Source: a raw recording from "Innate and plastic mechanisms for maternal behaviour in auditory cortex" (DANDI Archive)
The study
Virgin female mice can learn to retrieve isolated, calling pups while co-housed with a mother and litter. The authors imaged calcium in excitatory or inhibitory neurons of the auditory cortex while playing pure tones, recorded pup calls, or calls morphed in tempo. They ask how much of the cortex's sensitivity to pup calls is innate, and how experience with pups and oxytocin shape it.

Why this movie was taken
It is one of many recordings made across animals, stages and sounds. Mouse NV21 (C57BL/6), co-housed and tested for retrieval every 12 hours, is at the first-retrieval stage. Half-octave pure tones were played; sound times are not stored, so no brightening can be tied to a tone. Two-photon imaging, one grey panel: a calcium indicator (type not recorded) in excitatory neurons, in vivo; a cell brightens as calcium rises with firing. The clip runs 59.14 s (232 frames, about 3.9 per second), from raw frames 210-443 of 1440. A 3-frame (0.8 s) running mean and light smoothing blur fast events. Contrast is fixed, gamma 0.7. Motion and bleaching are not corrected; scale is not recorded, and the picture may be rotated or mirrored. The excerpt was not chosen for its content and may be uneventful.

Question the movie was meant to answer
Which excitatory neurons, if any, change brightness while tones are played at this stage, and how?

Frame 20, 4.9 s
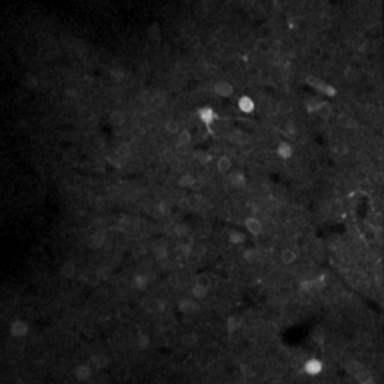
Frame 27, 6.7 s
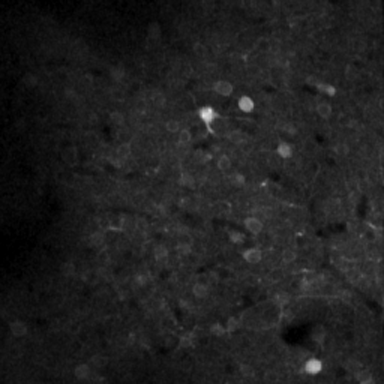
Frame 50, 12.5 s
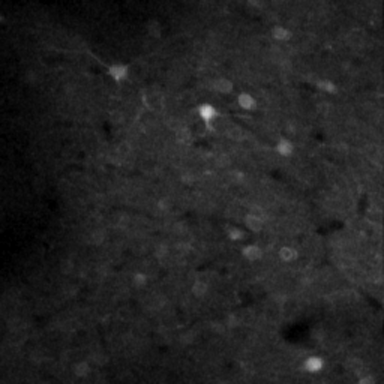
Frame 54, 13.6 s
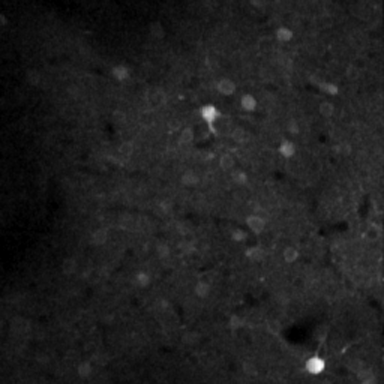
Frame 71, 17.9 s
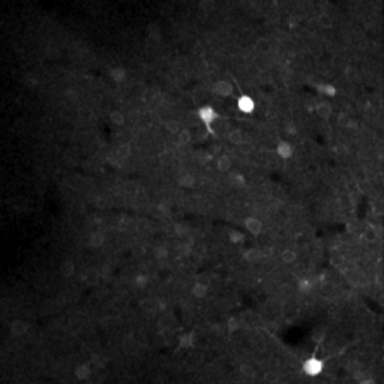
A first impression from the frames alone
The identity of the responding cells appears to repeat after nine 5.12 s steps (about 46 s). Frames and notes: the ring neuron beside the oval cell responds at 2.6 and 7.7 s, then the remote round soma at about 13 s. Later the ring neuron responds at 48.6 and 54 s, then the remote soma rises at 59.1 s. This is the same order (ring, ring, remote), nine steps later. One edge ring neuron also shows at both 2.0-3.3 and 48.4-48.9 s, and the small soma that peaks near 9.0 s peaks again near 55.8 s. The notes listed these times but not the repeat. Inference: nine half-octave tones span four octaves, so a nine-tone set played in fixed order would return each neuron's preferred tone at this lag. The ring neuron answering two adjacent steps and the remote soma the next would then resemble frequency tuning. Caveats: the clip holds only three overlapping steps, the match was found after looking, the remote soma and edge neurons also fire at 33.3 s, and the tone range and order are not given.

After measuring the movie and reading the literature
Two of eight neurons repeat; cycle unproven
Brain cells brightened on a regular 5.12-second beat and two of eight cells repeated their pattern 46 seconds later, but the other six did not and a second mouse showed no repeat, so a fixed nine-tone playing order is not established.

Excitatory neurons in auditory cortex often answer a narrow range of tones, so a cell should reappear when its tone returns. The first reader proposed that cell identities return after nine 5.12 s steps, as if nine tones were played in fixed order.

The count speaks against a general repeat. Of eight hand-chosen somata that respond in the first three steps, two repeat nine steps later and six do not. Five cells instead repeat after six steps, and across ten somata six steps is the best lag (p=0.06). In another tone recording, NV54, 0 of 15 early-active spots repeat, although a planted cycle was detected in at least 93% of runs. NV37 cannot decide, because no spot was active in its early overlapping steps.

What is there is clear. Mean brightness rises every 20 frames, and the same raw phase appears in both other tone recordings (p=0.014, 0.034) but also in one of three call recordings (p=0.018). A ring soma near the right centre-top answers steps 0, 1, 9 and 10 and no other, starting within a frame of the tick; alone it favours nine steps (p=0.016). A second soma matches at steps 2 and 11 but is equally strong at step 6. The small soma at 9.0 and 55.8 s fires off the clock.

Some measurements favour nine steps and must be reported. Automatic spots give uncorrected p=0.015 (corrected 0.14), and after merging 7 of 29 repeat (uncorrected p=0.012). Four cells picked by eye give 0.004. Lag nine also has the highest event overlap, 0.33 against 0.28 at lag six, but from 3 of 9 events. Whole-field similarity is 0.037, falling to 0.465 once shared amplitude is removed.

The best reading is ordinary step-selective, probably tone-selective, neurons with sounds in shuffled order (about 78%, inference). A fixed nine-tone order in this recording stays possible at about 17%, since cells can miss a repeat and NV54 may have used another order. The tests that would decide, the stimulus script and all 1440 frames, cannot be run here.

Running means and fixed contrast cannot create a 180-frame lag. The short excerpt can: with three step pairs, a chance match is easy to take for a cycle. Motion near 12-13 and 53-58 s may help field similarity but not the ring soma, which responds equally at still times.

The source paper could not be opened and the record gives no order. Selective responses to half-octave tones are known (PMC7331716). Nothing biological is left as new.

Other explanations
1. Fixed nine-tone order in this recording (about 17%). For: the ring soma; 1440/20 = 72 = 9 x 8 (arithmetic; 8 x 9 fits too); cells can miss a repeat. Against: 6 of 8 cells; NV54.

2. Fixed order rising in frequency (under 5%, part of rival 1). Against: remote soma answers 2, 6 and 11 but not 3 or 4.

3. Motion or focus artefact (under 5%). Shifts to 2.7 px at about 12-13 and 53-58 s, near steps 2, 10, 11, could inflate field similarity. The ring soma responds equally at still times (2.6, 7.7, 48.6 s) after registration and local background subtraction. The remote soma's two matching steps, 2 and 11, lie in or near moving periods, but its equal step-6 response (33.3 s) does not.

4. Data handling. The 3-frame mean blurs onset by about one frame and cannot create a 180-frame lag; one fixed contrast is used throughout; no bleaching correction was made, but responses are step differences. Excerpting could matter: a 232-frame window leaves only three pairs, so a chance match is easy to mistake for a cycle.

5. Off-clock small soma and dendrites at 9.0 and 55.8 s: probably spontaneous activity; map correlation only about 0.14, all-pair sd 0.058.

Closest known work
Nearest opened: PMC7331716 (passages): two-photon imaging of C57BL/6 auditory cortex, half-octave tones 3-48 kHz, 5 repeats, tone-responsive neurons with varied receptive fields. Same: step- or tone-selective single cells. Differs: known stimuli, four sound levels, no inference of order. Left as new: nothing biological; only a possible protocol detail.

PMC12685297 (opened, passages): says repeated tones recruit differing ensembles; random tone order. Explains possible missed repeats; optogenetic question differs.

PMC8387235 (opened, passages), a paper on virgin co-housing and oxytocin: tones in pseudo-random sequence at 0.5-1 Hz to locate auditory cortex for electrodes. Only an indirect lead to order here.

PMC11383378 (not opened; abstract): tone selectivity in awake mouse auditory cortex under psilocybin.

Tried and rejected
Whole-field similarity: lag-9 peak is mostly shared amplitude. Automatic spots: weak detector, 62 off-clock spots against 89 on-clock in main, and 79 kept. Frame recurrence maps: no lag-180 band. Event-map pairs: top pairs scatter over lags 19-201. Small soma as support: rejected, off the clock. NV37 as a negative: withdrawn, since none of its spots were active in the two overlapping early steps. Cell list and response thresholds were chosen by me after seeing traces.

